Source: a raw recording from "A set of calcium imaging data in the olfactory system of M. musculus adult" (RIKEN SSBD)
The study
In vivo two-photon GCaMP imaging at several stages of the adult mouse olfactory system (sensory neuron cell bodies, their axon terminals in glomeruli, mitral/tufted cells), comparing activity during nasal airflow and during odors at several dilutions.

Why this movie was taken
It is one of many narrow-strip trials, scanned fast (about 28 Hz) to follow single sniff cycles. A tracheotomized mouse receives artificial sniffing (one cycle per 0.6 s, inferred) and butyric acid 1:100 (inferred from the label) for 12 s. Onset at about 55 s is inferred from other trials of the series, not recorded. GCaMP3 reports calcium in mitral/tufted cells, probably dendrites in glomeruli (inferred). Both panels show the same 473 x 24 µm strip, 0.66 µm per pixel. Top: gray fluorescence. Bottom: dF/F against the 48-53 s mean, blurred; black no change, red to yellow to white increase, blue to cyan decrease. Frames are 0.109 s apart, each the mean of 3 scans, covering 48.0-75.8 s of an 81 s recording. There is no motion or bleaching correction, so tissue shifts or drift can also produce color.

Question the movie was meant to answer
Does mitral/tufted cell calcium change during sniffing and around the odor period, and if so where, when and in which direction?

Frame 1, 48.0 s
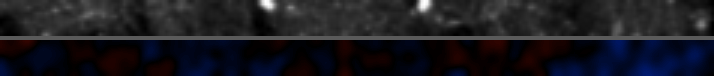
Mitral and tufted cells are the output neurons of the olfactory bulb: each sends a primary dendrite into one glomerulus, where sensory axons carrying a single receptor type release glutamate onto its tuft. Periglomerular and granule cells inhibit them in return, so an odor can raise or lower their firing. Depolarization and spikes admit calcium, which GCaMP3 reports with a lag of a few hundred milliseconds. In other work, airflow alone can pace these cells, partly because sensory neurons are mechanosensitive. Here the tracheotomy separates breathing from nasal flow, so the 0.6 s artificial sniff can be tested as a drive before butyric acid arrives, probably near 55 s.

The network is now in its pre-odor state. Dim, finely textured neuropil, probably intermingled dendrites, fills the strip, interrupted by darker gaps that may be vessels or unlabelled cells. Two compact, very bright spots show almost no matching dF/F, so they are probably strongly labelled or calcium-loaded structures rather than cells firing now. Calcium elsewhere sits close to baseline in weak, mixed patches, except that one end of the strip is slightly and broadly below its mean. That could be a trough between sniff-driven inputs, but one frame cannot separate it from tissue shift or noise.

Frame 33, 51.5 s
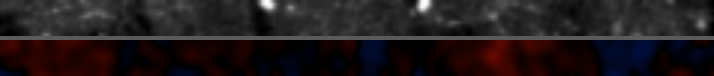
Before the expected odor, airflow alone is already pacing part of this mitral/tufted neuropil, once per artificial sniff. Calcium at the outer part of the opposite end and in the far end's neighbour rises and falls every 0.6 s by about 4-5% on each side of its mean, and the two crest together, near 48.4, 49.0 and 49.6 s and so on. The stretches on either side of the first very bright structure barely ripple, by about 1%.

The far end is uneven: it starts below its mean, then surges on two successive sniffs, at about 49.1 and 49.7 s, before sinking slightly low again by 51 s. Its low start therefore belongs to a slower lull that a burst interrupts.

Patches of this size are consistent with glomeruli, whose dendrites share one sensory input. In other work, airflow drives only about half of glomeruli at the sensory terminals, with strength that differs between receptors (reviewed in PMC13116878), so the rippling units probably receive mechanosensitive axons. Movement is an unlikely cause: the bright structures shift by less than 0.1 µm with the sniff, and the stretch between them stays flat.

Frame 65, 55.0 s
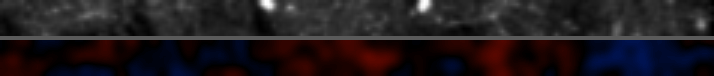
The airflow rhythm continues in the mitral/tufted neuropil, and a slower rise joins it just before the expected odor. The stretch between the two very bright structures, about 80 µm long and almost silent to airflow so far, sits near its mean until 53.5 s, rises to about 7% at 53.8 s, and is still mildly raised at 55.0 s, outlasting two sniffs. A shared increase in excitation could produce this: sensory axons and bursting external tufted cells drive the dendrites of one glomerulus together, and electrical coupling helps synchronize them.

Meanwhile the far end takes another brief surge at about 52.1 s, then settles slightly below its mean. Its neighbour and the outer part of the opposite end keep rippling at 0.6 s around nearly unchanged means. Their dips, such as the one near 53.6 s, are troughs between sniffs, so they need no extra inhibition or change of focus.

Nothing yet looks like an odor response: the changes remain as weak as earlier ones, and the new rise precedes the inferred onset.

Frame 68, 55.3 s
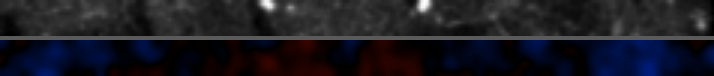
Calcium slips down across much of this mitral/tufted neuropil within half a sniff, while the stretch between the two very bright structures stays mildly raised. The far end's neighbour is still above its mean at 55.1 s, fades by 55.2 s and is slightly below by 55.3 s. The outer part of the opposite end goes from near its mean to weakly low over the same time, and the far end remains low.

This is the trough of the airflow rhythm: it arrives on the 0.6 s schedule of the preceding cycles and is no deeper than they were. Glutamate release from sensory axons probably pauses between inhalations, and periglomerular and granule cell inhibition may linger. GCaMP3 smooths the cycle, which helps explain why the swing is only a few percent.

The timing could also suit early odor-evoked inhibition, but an ordinary trough explains the fall, and there is still no clear response to butyric acid.

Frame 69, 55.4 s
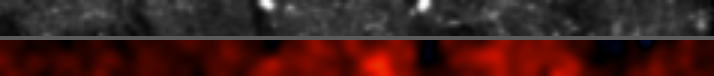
Calcium in the mitral/tufted neuropil jumps across nearly the whole strip within about 0.1 s, the first change here clearly larger than the airflow rhythm. It is strongest in the stretch between the two very bright structures, near the second one, and in the far end's neighbour, each now about 16% above its mean. The far end and the opposite end go from at or below their means to mildly raised, with small pockets near or just below baseline.

Many glomeruli rising together suggests a shared volley: sensory axons release glutamate as air enters the nose, and external tufted cells probably amplify it. The uneven strength would then reflect different receptor inputs. The jump starts where the rhythm was due to turn upward, so it rides on an inhalation, but its step in the neighbour is about twice the steepest airflow step, and the stretch that hardly followed airflow takes part fully. That favours a first sniff of butyric acid.

The GCaMP3 fluorescence itself brightens and some fine processes become visible, probably because their dendrites fill with calcium; the bright structures stay in place. Persistence or repetition at 0.6 s would support a neural response.

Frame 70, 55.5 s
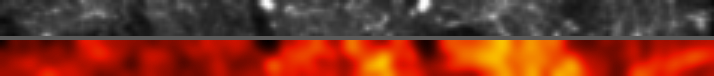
Calcium keeps climbing in the mitral/tufted dendrites across nearly the whole strip, so the volley that began by 55.4 s is still building. The far end's neighbour now leads: a patch about 90 µm long, roughly glomerulus-sized, overtakes the stretch between the two very bright structures, where the rise is strongest near the second one. The far end also catches up and its small pockets below the mean disappear, while the opposite end rises less.

A rise over two successive frames argues against single-frame noise and suits GCaMP3, which lags spikes and sums calcium from a burst. Probably sensory axons are still releasing glutamate, with external tufted cells recruiting each glomerulus and receptor input setting its strength. The dark gaps beside the bright structures hardly change, arguing against a uniform light artifact. Fine processes in the leading patch stand out more, from calcium or a focus shift. The neighbour is now about 50% above its mean, some ten times its airflow swing, so a first butyric acid sniff is much likelier than ordinary airflow.

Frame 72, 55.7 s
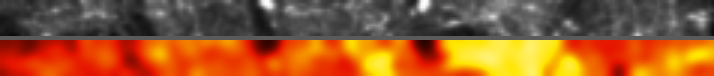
Calcium in the mitral/tufted dendrites is still rising, but the first volley is cresting in most units. The far end's neighbour has already made its steepest gain by 55.5 s, rises strongly again by 55.6 s and adds little by 55.7 s. The outermost part of the opposite end, the weakest responder, slows just as early, and so does the stretch between the bright structures. The stretch leading up to the first very bright structure starts late and keeps climbing, and the far end also continues upward.

Strong and weak units slow together, about 0.4 s after the rise began, which points to a common clock: the inhalation ends, sensory release wanes, and periglomerular inhibition catches up. Only the stretch before the first bright structure clearly lags, perhaps through weaker or slower input; in other work, odors recruit glomeruli at different latencies within a sniff. The leader's fairly abrupt edge against a less active stretch fits a glomerular boundary, although all patches share the rise.

Fine processes stay in place while the leading patch brightens, so focus shift alone is a weaker explanation. The size, far above the airflow swing, favours butyric acid.

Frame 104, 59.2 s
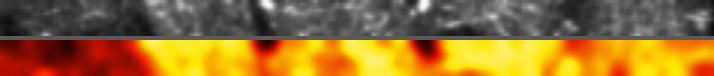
The mitral/tufted dendrites now hold a sustained calcium elevation, refilled once per sniff. This strongly favours butyric acid, since airflow alone moved them by only a few percent. All active units crest and dip together every 0.6 s on top of the plateau, by about 14% on each side in the far end's neighbour and less elsewhere. The first sniff crests at 55.7 s and the second lifts the neighbour to its peak, about 117%, near 56.3 s. Sensory axons probably release glutamate at each inhalation before GCaMP3 has decayed. The bright structures show no matching shift, and fine processes stay in place.

The opposite end proves to be two units. The stretch before the first very bright structure jumps on the second sniff, stays high, and peaks only near 58.2 s, whereas the outermost 95 µm reaches about 39% near 56.3 s, then fades to less than half of that by 59.2 s. Their sharp border follows a dark gap, probably between glomeruli. Weaker receptor input, adaptation or lateral inhibition could explain the fading.

The neighbour's crests decline slightly after 56.3 s, probably from receptor adaptation or inhibition of sensory terminals.

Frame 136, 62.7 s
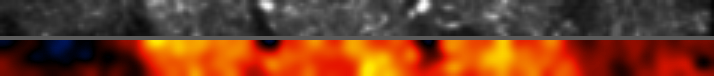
Calcium in the mitral/tufted dendrites is now falling, although butyric acid should still be flowing until about 67 s, so the response is adapting. The sniff pulses persist on the declining level. Receptor desensitization, inhibition of sensory terminals by periglomerular cells, or both could cut glutamate release at each sniff; in one study with similar imaging, habituation after long odor exposure arose mainly in the sensory neurons (PMC4585128).

Each unit declines differently. The far end loses most, from crests of about 65% to only weakly raised by 62.7 s, with a trough at 59.7 s and a crest at 60.1 s along the way. In its neighbour successive crests shrink from about 87% to 67% by 61.5 s and then level off; the plunge between 60.4 and 60.8 s is one sniff trough, from which calcium rebounds. A sharp border lies between the two. The stretch before the first very bright structure stays among the highest.

The outermost unit sinks nearly to baseline, and from about 62 s a pocket dips just below its mean at each trough, possibly through lateral inhibition. The very bright structures also edge below theirs as the tissue drifts sideways by about half a micrometre.

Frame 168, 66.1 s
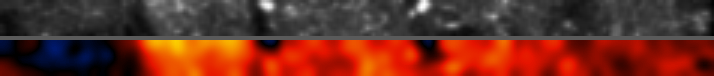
Butyric acid should still be present, and the mitral/tufted dendrites keep a reduced but sustained calcium elevation, so adaptation is slowing and remains incomplete. Sensory axons probably still release some glutamate with each sniff, since every active unit goes on pulsing at 0.6 s.

The units diverge further. Crests in the far end's neighbour and in the stretch between the two very bright structures ease gradually, while the stretch before the first bright structure takes one unusually strong pulse at 64.2 s, then settles back as the most active unit. Its receptors may desensitize less, or its sensory terminals may receive weaker inhibition. The far end stops falling and pulses around a weak elevation.

In the outermost unit the pocket below the mean opens at each trough and shrinks at each crest, growing broader overall by 65.6-66.1 s as the unit's level slides toward baseline. It crests together with its active neighbour, so sniff-by-sniff lateral inhibition from that neighbour is not what shapes it; both probably follow the same inhalations. The slow slide could still involve inhibition, or adaptation that leaves little odor drive.

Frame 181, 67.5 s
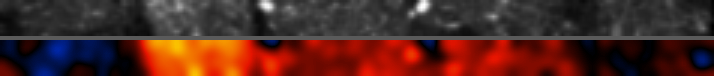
Odor drive to the mitral/tufted dendrites takes its last regular pulses and then begins to fail in most units. The far end's neighbour crests at about 66.5 s, dips to a trough at 66.8 s, crests again near 67.0 s and falls through 67.5 s. The trough comes 0.6 to 0.7 s after the one at 66.1 s, as in earlier cycles. The other active units follow with smaller swings. Probably each sniff renews glutamate release from sensory axons, with GCaMP3 blurring the pulses.

The final fall is different: by 67.5 s the neighbour and the stretch between the very bright structures are each at about 19%, well under their earlier troughs of over 30%, and the far end is close to baseline. The stretch before the first bright structure stays high. This probably begins odor offset near 67 s, although the next inhalation has still to show whether those units refill.

The outermost pocket shrinks and regrows in phase with its active neighbour, then spreads as the unit's mean drops below zero, which again argues against inhibition traded sniff by sniff.

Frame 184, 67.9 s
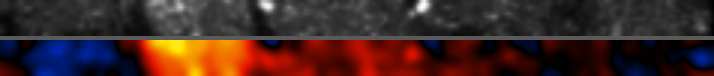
Mitral/tufted dendrites in the far end's neighbour are losing their drive: calcium falls through every frame from 67.5 s to near baseline, with small pockets just below it by 67.9 s. The last crest was near 67.0 s, so a sniff-driven rise was due around 67.6-67.7 s, and none appears in this unit. The likeliest reason is that butyric acid is clearing, near the inferred end at 67 s, so sensory axons stop renewing glutamate release while GCaMP3 decays.

Offset is not uniform. The stretch between the very bright structures eases only from about 19 to 16%, as if one weak pulse slowed its fall. The stretch before the first takes a full extra sniff: its calcium climbs from about 48 to 59% by 67.7-67.8 s, then starts down again by 67.9 s. Its receptors may release the odor more slowly or respond to lower concentrations, or its external tufted cells may sustain the burst.

The outermost unit sinks to about 7% below its mean and shows no pulse on this sniff. Lateral inhibition remains possible, but the unit may simply be losing both its odor input and the airflow input that was part of its pre-odor mean.

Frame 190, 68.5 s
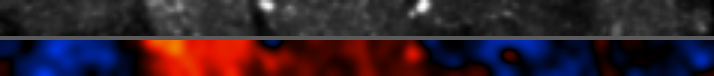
Odor drive is now fading in the unit that held out longest, but in steps set by the sniff. Calcium in the mitral/tufted dendrites before the first very bright structure drops by 68.0 s, holds with a small bump at 68.2 s, then drops again to about 30% by 68.5 s, though it remains the most active unit. The bump comes about half a second after the crest at 67.7 s, so it is probably a weaker refill on the next inhalation. This unit's decline starts one sniff after its neighbours', consistent with slower odor release by its receptors or greater sensitivity to what remains.

The stretch between the bright structures sinks until about 68.3 s, then barely recovers. The far end's neighbour passes through baseline to broadly below it by 68.4-68.5 s, leaving one small raised spot. Lingering periglomerular inhibition, reduced spiking after the burst or loss of airflow input could cause this undershoot.

The outermost unit stays about 9% below its mean while its active neighbour declines, giving no sign yet of release from lateral inhibition.

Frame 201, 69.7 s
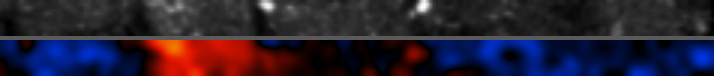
The mitral/tufted dendrites before the first very bright structure are still being driven, once per sniff, about 2 s after the inferred odor end. Their calcium is low at 68.5, 69.1 and 69.7 s, recovers by 68.7 s, and climbs higher at 69.3-69.5 s. Troughs about 0.6 s apart match the sniff cycle. Probably butyric acid lingering in the nasal mucus or airway still activates sensitive receptors there, and each sniff renews glutamate release; other work with artificial inhalation also attributes small responses just after odor to incomplete clearance (PMC6597857). The far end dips and recovers weakly at similar times, consistent with shared airflow input.

The stretch between the bright structures does switch off, reaching baseline with pockets below it by 69.3-69.5 s, apart from its two edges. The far end's neighbour stays below its mean, and its small raised spot fades by 69.7 s.

The outermost unit lies about 9-10% below its mean, and the clear airflow ripple it carried before the odor has nearly vanished. Bleaching or drift would not remove a rhythm, so this unit has probably lost its airflow-driven input, through adapted sensory neurons or inhibited terminals.

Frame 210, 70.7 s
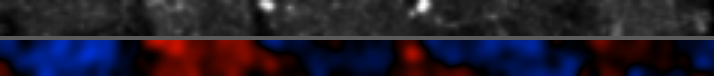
The mitral/tufted dendrites before the first very bright structure take one more clear pulse of drive, then almost fail to respond to the next sniff. Their calcium climbs from 69.7 s to a peak near 70.0 s, about 0.6 s after the previous high, supporting sniff-paced input. It then falls, pauses with only a slight hold at 70.4-70.5 s, when the next rise was due, and drops further to about 13% by 70.7 s. Probably butyric acid has cleared so far that this inhalation released little glutamate; one weak cycle cannot prove final offset.

The far end does the reverse: it stays low until 70.4 s, then part rises above its mean by 70.6 s and eases slightly. This resembles its brief pre-odor surges, so a spontaneous or airflow-driven burst is plausible.

The stretch between the bright structures slips slightly below baseline, except at its edges. The outermost unit stays low as its active neighbour fades, further weakening lateral inhibition from that neighbour.

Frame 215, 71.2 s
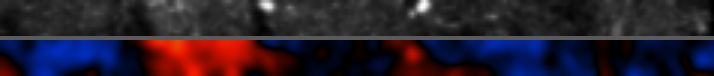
The mitral/tufted dendrites before the first very bright structure are driven again. Their calcium keeps sinking to about 70.9 s, turns up by 71.0 s and climbs steeply through 71.2 s, well above its level at 70.7 s and with GCaMP3 itself slightly brighter. The rise comes about 1.2 s after the 70.0 s peak, or two sniff cycles, so a nearly ineffective sniff is followed by an effective one. Lingering butyric acid near the threshold of sensitive receptors could do this, with external tufted cells magnifying small differences between sniffs. A spontaneous or airflow-triggered burst is also possible.

The surge stops at the border with the outermost unit, which stays low, and the far end meanwhile fades from mildly raised to near or below its mean. This argues against a strip-wide movement artifact, though not a local one. The stretch between the bright structures drifts back toward baseline, suggesting its undershoot is easing.

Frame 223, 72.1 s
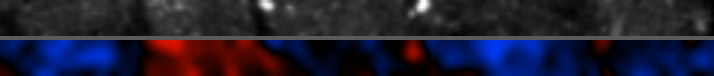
The mitral/tufted dendrites before the first very bright structure are still paced by the sniff, but each pulse now does less. Calcium holds through 71.3 s, falls by 71.6 s, recovers slightly at 71.8 s, then sinks to 72.1 s, most clearly on the side nearer the first bright structure. The small recovery comes about 0.6 s after the surge, and with earlier highs near 69.4 and 70.0 s it fits one sniff schedule with a very weak beat near 70.5 s. That favours airflow-timed input of uneven strength over a purely spontaneous burst, probably from lingering butyric acid. The far end also rises briefly at 71.8 s, so shared airflow input could contribute.

The far end's neighbour stays about 10% below its mean, some 5 s after the inferred offset, with only a faint sniff ripple left on that low level. Brief periglomerular inhibition alone would not easily explain this; lasting loss of airflow-driven firing could, and would also account for the weakened ripple. The persistent raised spot beside the second bright structure coincides with a small process there, so it could be lasting calcium or slight displacement.

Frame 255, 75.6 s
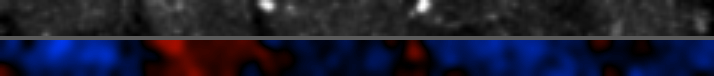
The odor-driven mitral/tufted population is settling, but about 8 s after the inferred offset it has not returned to its pre-odor state. Calcium before the first very bright structure thins slowly, with small bumps still arriving about once per sniff, for example near 73.0 and 74.7 s. Pockets reach baseline by 75.0 s, then partly recover at 75.6 s. Traces of butyric acid or continued external tufted cell bursting could sustain it.

The far end's neighbour stays near 9% below its mean with a ripple of about 2% at 0.6 s, weaker than the 4-5% of its pre-odor rhythm; its shallower moments, such as 73.5 s, are crests and not recovery. The stretch between the bright structures only hovers near or slightly below baseline.

The outermost unit also remains about 10% low, with a ripple of only about 1%, and shows no lasting rise as its active neighbour weakens. That gives no support for lateral inhibition from that neighbour. Both low units followed airflow before the odor and have lost most of that rhythm, so reduced airflow-driven input is the simplest explanation. Bleaching alone would lower the stretch between the bright structures similarly, and it does not.

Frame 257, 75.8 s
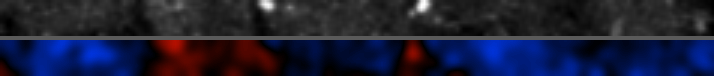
Within this last fraction of a sniff the mitral/tufted dendrites change little. The unit before the first very bright structure keeps its weak, patchy calcium elevation, about 7%, so some activity or a shifted baseline outlasts butyric acid by more than 8 s. The outermost unit stays low.

The far end's neighbour deepens by about 3% at 75.7 s and holds there, while the far end loses its small raised spots and slips below its mean. This is about the size and speed of the faint remaining sniff ripple, so it is probably another trough as airflow-driven input pauses.

Overall, airflow paced some units before the odor, and the odor period brought a broad, sniff-paced calcium rise that adapted and ended unit by unit. Afterwards the two most airflow-responsive units stayed low with a weakened rhythm. Reduced sensory input explains this better than bleaching or drift, though adaptation of sensory neurons and inhibition of their terminals cannot be told apart.

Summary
Mitral and tufted cells receive glutamate from sensory axons on dendrites confined to single glomeruli, while local interneurons inhibit them; GCaMP3 reports the resulting calcium with a lag. From 48 to 55 s, airflow alone paced two units, the outermost one and the far end's neighbour, at 0.6 s by about 4-5%; the far end surged on occasional sniffs and the other stretches hardly followed. Calcium then rose across almost the whole strip at 55.4 s and built over the first two sniffs, probably as butyric acid drove many glomeruli together, to about 40% in the outermost unit and 90-120% elsewhere. It kept pulsing with every sniff while it adapted: the outermost unit and far end faded most, and the unit before the first bright structure became the most active. After a last shared crest near 67.0 s, the neighbour lost its elevation by 67.9 s and the stretch between the bright structures by about 69.4 s. The unit before the first bright structure kept pulsing, unevenly and ever more weakly, and was still slightly raised at 75.8 s. The outermost unit and neighbour stayed about 9-10% below their pre-odor means, with most of their airflow rhythm gone. Differences in receptor input, adaptation and inhibition probably explain this divergence.

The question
Largely answered. Sniffing changes calcium before the odor: a 0.6 s rhythm of 4-5% in two units, about 1% in the stretches beside the first bright structure and irregular at the far end. During the odor period all units increase from 55.4 s and follow the same rhythm, up to about 14% on each side of the plateau in the neighbour. They fall unit by unit after 67.0 s. Decreases appear mainly after the odor, in the two airflow-responsive units (outermost from about 67.4 s, with shallow pockets at sniff troughs from about 62 s; neighbour from 68.4 s). Three repeat trials of this field show the same onset, rhythm, order of offset and undershoot, with the pre-odor level restored at the start of each, so bleaching cannot explain the drop. Sniff-locked movement of the bright structures is about 0.1 µm or less. Odor and sniff times remain inferred, and there is no odor-free trial, so the drop cannot be assigned to adaptation or inhibition.

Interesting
1. The units that followed airflow best before the odor are the ones that lie low afterwards, with their rhythm cut to about a quarter in the outermost unit and under half in the neighbour. In other work airflow excites sensory axons of about half of all glomeruli (reviewed in PMC13116878). Odor may therefore leave mechanosensitive receptors adapted, so that both the mean and the ripple fall; an alternative is a circuit-driven inverted response after odor, seen in awake mice (PMC13066794). The effect is repeatable; the mechanism is a guess. Image sensory terminals in the same glomeruli, with and without GABA-B block, and follow recovery for longer.

2. The unit before the first bright structure outlasts the odor, with sniff pulses of uneven size, one nearly missing near 70.5 s. Odor lingering near threshold in the nose is likely. Persistence is repeatable across trials, the weak beat is not established. Record sniff and odor concentration and vary dilution.

3. Adjacent units adapt and switch off at different times, in the same order in all four trials, so the differences are stable features of these glomeruli. Yet the outermost unit crests together with its active neighbour and not against it, which gives no support to sniff-by-sniff lateral inhibition. Compare terminal calcium or glutamate release with dendritic calcium to separate receptor desensitization from presynaptic inhibition.

